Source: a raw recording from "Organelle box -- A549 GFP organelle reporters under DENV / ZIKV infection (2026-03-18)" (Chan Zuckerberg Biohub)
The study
Live human A549 lung adenocarcinoma cells, each well carrying one GFP-tagged organelle marker, were imaged in 3D on a spinning-disk confocal in uninfected, Dengue-virus and Zika-virus wells. The collection records organelle reporters and label-free cell structure over time under these conditions.

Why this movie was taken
It is one of 9 Dengue fields with this marker, all from well C5; Zika fields (well D5) and uninfected fields (wells A5, B5) serve for comparison. It was not chosen for what it shows and may be uneventful. Left panel: GFP-tagged ATP1B3, a plasma membrane marker, as a maximum projection that may not span the whole cell depth, shown with gamma 0.7 and fixed contrast; the brightest parts can saturate. Right panel: label-free phase of the same field, one plane. Scale 0.353 µm per pixel. Four frames, 0, 6, 12 and 18 h after the first; filming began a few hours after virus was added, dose not given. No channel reports which cells are infected. Cells can move, divide or detach unseen between frames. Bleaching, drift and focus are uncorrected; fields of one well may overlap and are not independent replicates.

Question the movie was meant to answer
Do the distribution and brightness of the ATP1B3 reporter, and the shape, number and arrangement of the cells, change over 18 h in a Dengue-virus-treated well, and if so how, compared with uninfected and Zika wells?

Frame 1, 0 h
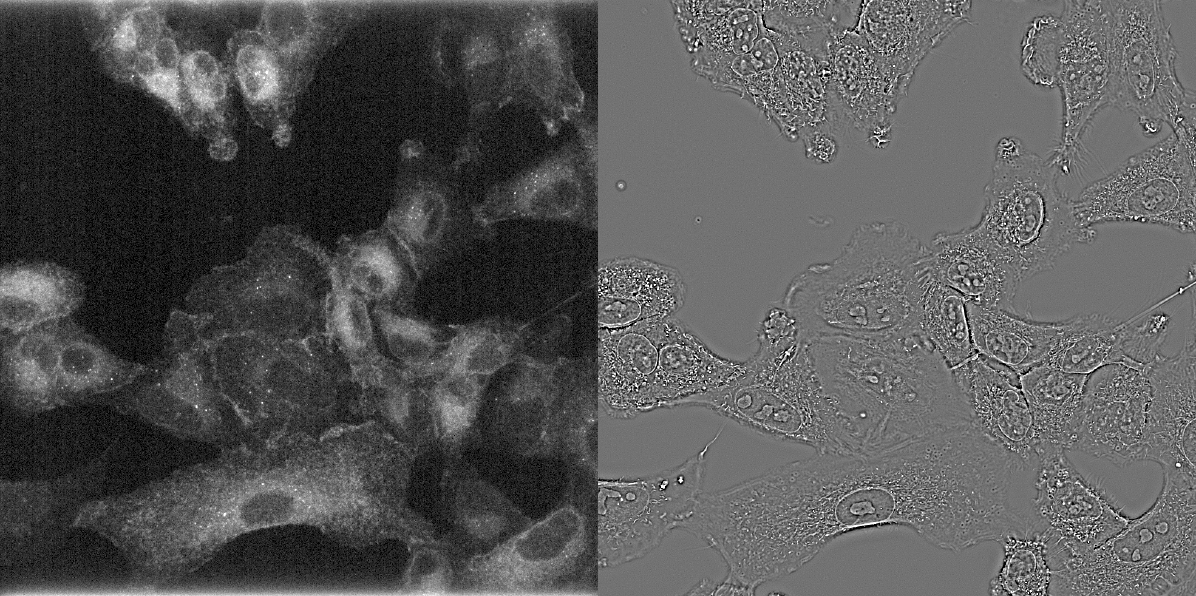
The A549 cells carry GFP on ATP1B3, the β3 subunit of the Na⁺/K⁺-ATPase. Known biology: the β subunit pairs with a catalytic α subunit in the ER, and only the assembled complex travels through the Golgi to the plasma membrane [PMC8192048], where it exports three Na⁺ for every two K⁺ imported, sustaining ion gradients and cell volume. Endocytosis returns some pumps to internal compartments. Dengue virus remodels ER membranes for replication and assembles there, so infection could disturb this route, although nothing here identifies infected cells.

At this first time point the cells are attached in loose islands with open substrate between them, and most have intact nuclei with clear nucleoli. ATP1B3 marks cell margins and contacts only modestly; much of it lies around dark nuclei, with a rim in some cells, probably reflecting an ER/Golgi pool. In several compact cells that pool is already massed on one side of the nucleus, while in spread cells it is diffuse. Bright puncta are probably endosomes or other carriers. Compact cells look brighter than most spread ones, perhaps through thickness or expression. Several cells end in rounded, granular, ATP1B3-bearing knobs, probably retracted or blebbing cell tips. An uninfected field has the same knobs on cell tips at this time, so they need no virus to form.

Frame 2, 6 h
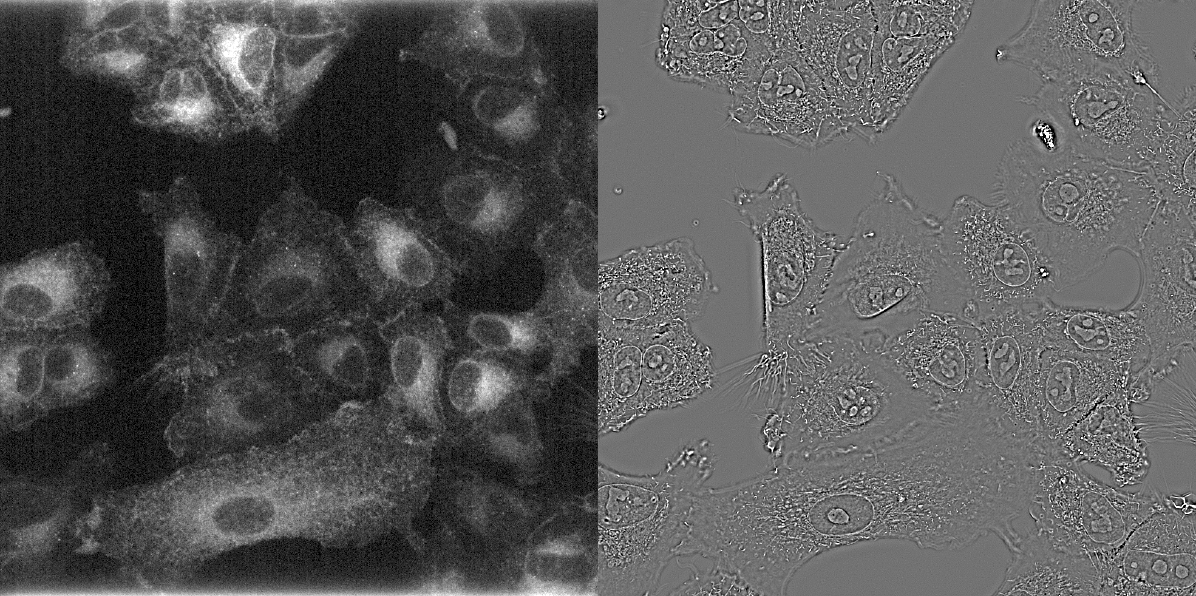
More A549 cells now hold ATP1B3 in a dense mass on one side of the nucleus, often continuous with a rim around it. Compact cells had such pools at 0 h, but they are now sharper and appear in spread cells whose signal was diffuse: pools more than three times brighter than the surrounding cytoplasm have roughly doubled. The nuclear envelope is continuous with the ER, so the rim suggests an ER pool; the mass could be crowded ER, Golgi, or both. Flaviviruses including Dengue are known to concentrate ER beside the nucleus [PMC10754076], so slowed export of the pump subunit is possible, but higher synthesis or cell polarity could look similar, and uninfected cells in this experiment also carry one-sided pools, though usually broader ones. Surface delivery has not failed: margins and contacts remain marked, more distinctly in the upper island. The large spread cell still has no compact mass, so the response is uneven.

The cells are also migrating and respreading, leaving retraction fibres at trailing edges. The upper island has advanced over the ground where its rounded knobs lay, and its cells look intact, so the knobs were probably reabsorbed as the tips spread again, or shed. Nuclei and nucleoli show no widespread damage.

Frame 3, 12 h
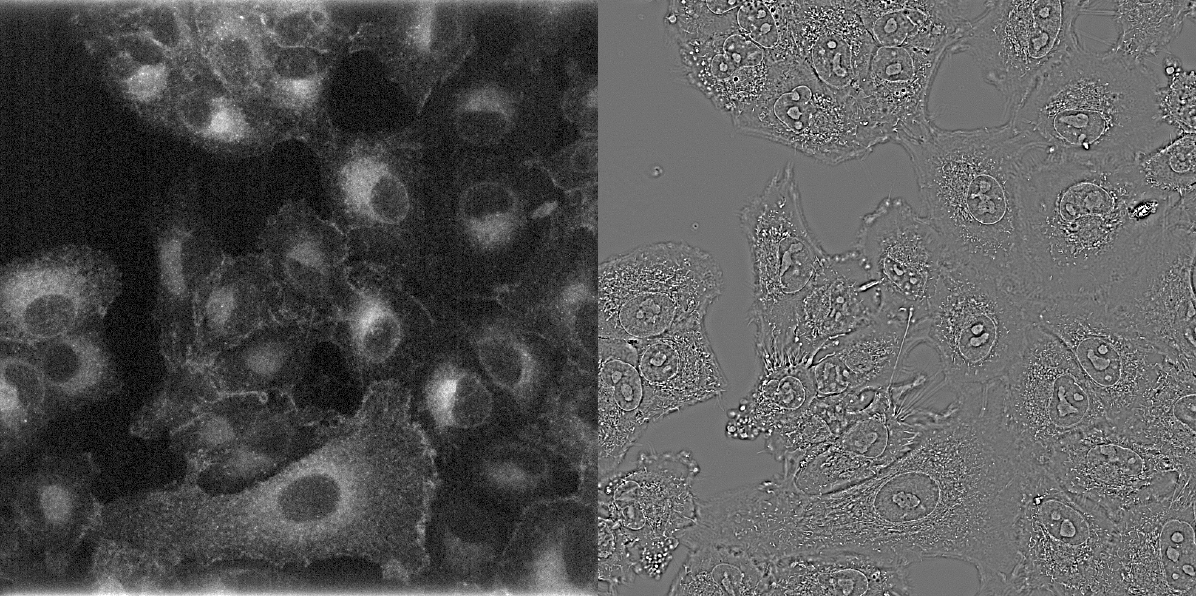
Many A549 cells still hold ATP1B3 in a dense mass beside the nucleus, with a fainter perinuclear rim. Its presence in two successive frames makes a momentary focus effect less likely. The masses face different ways in neighbouring cells, so a shared migration direction does not explain them. Several nuclei are flattened or hollowed where a mass abuts them, so the mass is probably a compact organelle crowd pressing on the nucleus. In other work Zika-infected cells gather ER into a body that bends the nucleus into a bean shape, and Dengue builds a similar one more slowly [PMC8699624]; uninfected cells here show occasional flat-sided nuclei too, so this is suggestive only. The cells as a whole are about a fifth dimmer than at 0 h, whereas three uninfected fields are not. In the large spread cell, ATP1B3 beside the nucleus is about as bright as before but the outer cytoplasm has dimmed, so the pool has become more nucleus-centred. Its nucleus has enlarged by about a third since 0 h (225 to 305 µm²), fitting growth before division. Its margin and thin contacts elsewhere stay marked, so pump subunit still occupies the surface.

The central group has changed most: several small, overlapping cells with short processes occupy ground held by fewer, broader cells at 6 h. Unseen divisions are likely, though immigration could contribute. Spreading cells now join the upper island to the cells below. Two cells bordering the open ground have beaded, probably blebbing edges, but most nuclei and nucleoli look intact, without widespread cell death.

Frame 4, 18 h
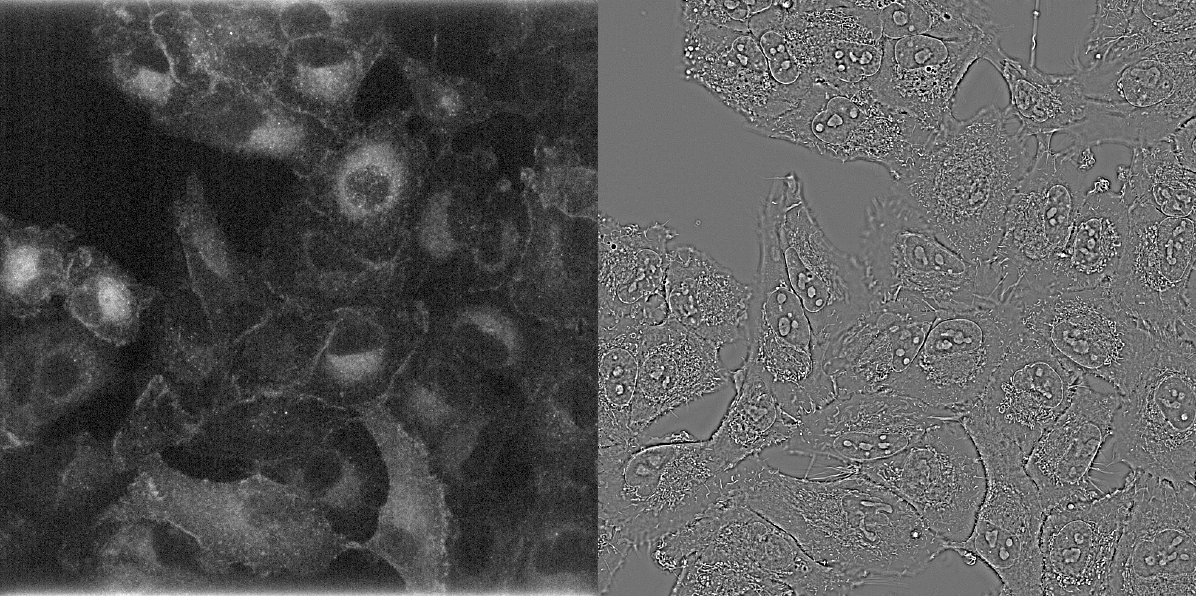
The A549 cells have probably kept proliferating and respreading; the field now holds nearly 40 nuclei, against roughly 30 at the start. Where the large ATP1B3-bright cell lay at 12 h, two separated cells now carry similarly dispersed signal, with a dim cell between them. The simplest reading is an unseen division of that cell with its enlarged nucleus, both daughters inheriting the reporter; the one clearly outlined nucleus is about a third smaller, although cell movement could also produce this. The crowded central cells have flattened and meet along smoother contacts marked by thin ATP1B3 lines, so pump subunit is still present at the surface.

ATP1B3 has dimmed across most of the field, to about 30% below the 0 h mean over cell-covered area. A second Dengue field and a Zika field dim as much, while three uninfected fields hold steady or brighten under the same filming, so bleaching alone is unlikely. Flaviviruses are known to repress host translation, in A549 cells too for Dengue [PMC5225315], so reduced reporter synthesis is a plausible cause, but well-to-well differences or focus could contribute. The pools have dimmed as well, though many cells keep one: a central cell has a sharp crescent hollowing its nucleus, another a full ring, and the upper island keeps its masses. This argues against a simple export block that steadily fills the ER. Two left-hand cells, perhaps daughters of the bright cell there at 12 h, now hold especially dense masses beside their nuclei. Nuclei and nucleoli remain mostly intact, without widespread death.

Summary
ATP1B3 is the β3 subunit of the Na⁺/K⁺-ATPase. It is known to assemble with an α subunit in the ER and travel through the Golgi to the surface, where the pump maintains ion gradients and cell volume. At 0 h the A549 cells formed loose islands; spread cells had diffuse internal ATP1B3, several compact cells already had a one-sided pool, and margins were modestly marked. At 6 h more cells held a dense pool beside the nucleus, often with a perinuclear rim, while margins and contacts stayed marked. At 12 h these pools persisted, facing different ways in neighbouring cells and flattening some nuclei, and small overlapping cells crowded the centre. By 18 h the cells had respread into a more continuous sheet. Many kept a pool, but most were dimmer, and thin contacts remained labelled. The large dispersed-signal cell had probably divided. Delivery to the surface therefore never visibly failed, and most cells kept spreading with intact nuclei. The pools fit crowded ER, Golgi or both, whether ordinary or altered by virus.

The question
The movie and its comparison fields answer this partly. Within this field, dense juxtanuclear pools become sharper and more common from 0 to 6 and 12 h; then signal falls, to about 30% below the 0 h mean over cell-covered area at 18 h. A second Dengue field and a Zika field dim similarly, while three uninfected fields, from two wells, stay level or brighten, so bleaching alone is unlikely; repressed host synthesis is plausible but unproven. Sharp pools at 6 and 12 h are more frequent here and in the Zika field than in the uninfected fields, but the second Dengue field shows no clear excess at 6 h, and uninfected cells also carry pools. Cells move, reshape and fill open ground throughout, and nuclei rise from roughly 30 to nearly 40, probably through unseen division and some immigration. Uninfected fields also fill in, so no growth arrest is evident. Widespread death is not seen. Dengue is a candidate cause of the dimming, but infected cells are unmarked and there is one well each for Dengue and Zika.

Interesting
1. The large spread cell never forms a compact one-sided pool while neighbours do, though its signal becomes more nucleus-centred by 12 h; two similar cells replace it at 18 h. This could be a heritable difference in expression or trafficking. Its nucleus grew by about a third before the replacement, which supports division. I am fairly sure of the contrast and moderately sure of the lineage. Frequent imaging with ER, Golgi and viral-antigen staining would test it.

2. Dense pools abut nuclei along a nearly straight or hollowed edge (12 h, and a central cell at 18 h), and the nuclear outline in the label-free view follows that edge, so the mass probably indents the nucleus. Zika and Dengue replication bodies do this in other cells [PMC8699624], but uninfected cells here occasionally look similar. Confidence is moderate. The original 3D stacks with DNA and viral double-stranded RNA stains, compared across wells, would show whether such cells are infected.

3. Rounded, granular, ATP1B3-bearing knobs at 0 h are gone from the upper island by 6 h, when its edge has advanced over their positions. Similar knobs tip cells in an uninfected field at 0 h, so they probably reflect ordinary retraction, or handling before filming, and not virus. Their loss is clear, their fate unknown. Imaging every few minutes would show whether they are reabsorbed or shed.

